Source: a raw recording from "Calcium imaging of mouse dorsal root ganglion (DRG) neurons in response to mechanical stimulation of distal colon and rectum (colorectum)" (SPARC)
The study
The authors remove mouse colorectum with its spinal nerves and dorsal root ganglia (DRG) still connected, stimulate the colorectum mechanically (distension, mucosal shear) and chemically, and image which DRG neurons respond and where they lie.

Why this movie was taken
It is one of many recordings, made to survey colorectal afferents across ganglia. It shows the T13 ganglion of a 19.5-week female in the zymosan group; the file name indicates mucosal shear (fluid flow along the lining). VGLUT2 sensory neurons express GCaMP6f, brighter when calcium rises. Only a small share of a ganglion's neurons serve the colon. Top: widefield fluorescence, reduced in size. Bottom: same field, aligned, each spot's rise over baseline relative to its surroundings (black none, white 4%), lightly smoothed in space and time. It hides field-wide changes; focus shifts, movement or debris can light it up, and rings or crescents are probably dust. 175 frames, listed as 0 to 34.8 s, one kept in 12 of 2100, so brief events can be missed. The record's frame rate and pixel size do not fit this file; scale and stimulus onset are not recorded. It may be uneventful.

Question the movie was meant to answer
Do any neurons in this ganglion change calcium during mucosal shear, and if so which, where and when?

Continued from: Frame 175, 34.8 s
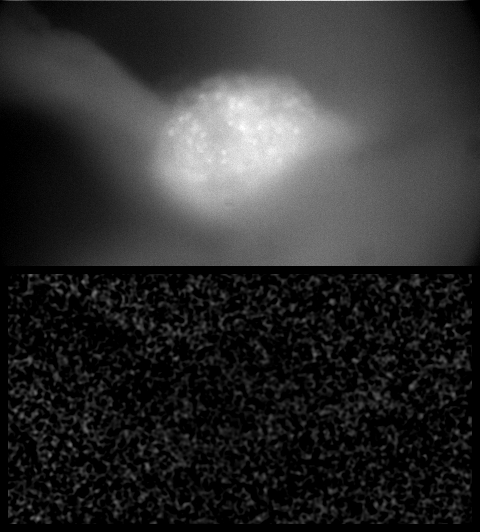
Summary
The T13 ganglion houses sensory neurons whose axons link the viscera and body wall to the spinal cord. In colonic afferents, shear should open mechanically gated channels at the endings. The resulting spikes can invade the soma, where calcium entry brightens GCaMP6f. Little of this was seen: the bright somata kept their pattern from 0 to 34.8 s.

One dim soma in the upper part nearer the trunk gave two brief transients, about 3% at 14.8–15.0 s and 2.4% at 15.6–15.8 s, each decaying within roughly half a second. Three other places changed by about 1% or less. One in the half away from the trunk and one about two soma widths from the transient cell were slightly raised from the start and faded by about 18 s as the ganglion crept sideways. A lower central pair stepped up at 27.0 s and faded by about 31 s.

The nerve trunk flexed mainly at 5–13 s and 17–19 s, its edge swinging by up to about a soma's width while the ganglion moved far less. The whole field dimmed by about 2% near 5 s, briefly, and by about 5% from 31.0 s to the end. Tissue without focused somata dimmed too, so neither is a calcium change.

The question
The movie answers only partly. No focused neuron shows strong, sustained firing. The best candidate is the soma with two transients near 15 and 16 s: their fast steps, decay, compactness and still neighbours favour calcium, but they are small and come from one cell. The lower central pair is second and doubtful.

Weak sensitivity alone does not explain the silence. During probable distension of the same ganglion, three other neurons rose by about 3.6–5.8%; here those cells stayed flat. In two other shear recordings of this dataset, the ganglion or light level shifts abruptly near 4.6 and 26.5 s. Here movement and dimming begin at 4.8 s, so flow may have started then, with both transients falling during it. That is an inference from timing, and the end of flow is unclear. Sparse firing, deeper cells and events between retained frames remain possible. If frames were taken at 100 per second, as in lumbosacral work with this method (PMC6513768), all listed times shrink to about 60%.

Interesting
1. Somata differ steadily in resting fluorescence. This could reflect neuron subtype, indicator level, resting calcium, health or depth. The difference is certain; its cause is unknown. Focal stacks, a calcium-independent co-expressed marker and a final high-potassium stimulus would separate these, and confirm that quiet neurons can respond.

2. The trunk flexes about every 1.4–1.6 s from 5 to 13 s, then irregularly. Gut contraction pulling on the nerve, or perfusion, could drive it. Movement is nearly certain; its source is a guess. Filming the gut simultaneously, pausing flow, or relaxing the muscle with nifedipine would help, though nifedipine may also reduce somatic calcium entry. Logging pump and lamp would explain the light steps near 5 and 31 s.

3. The soma that fired twice showed no clear rise during distension, while the distension-responsive cells were silent here. Mucosal afferents respond to shear but not distension (PMC6513768), so this could be one, sampled by chance. Confidence is low: one cell, two events, no stimulus clock. Repeated shear and distension with full-rate traces, and gentle stroking of the mucosa, would test it.

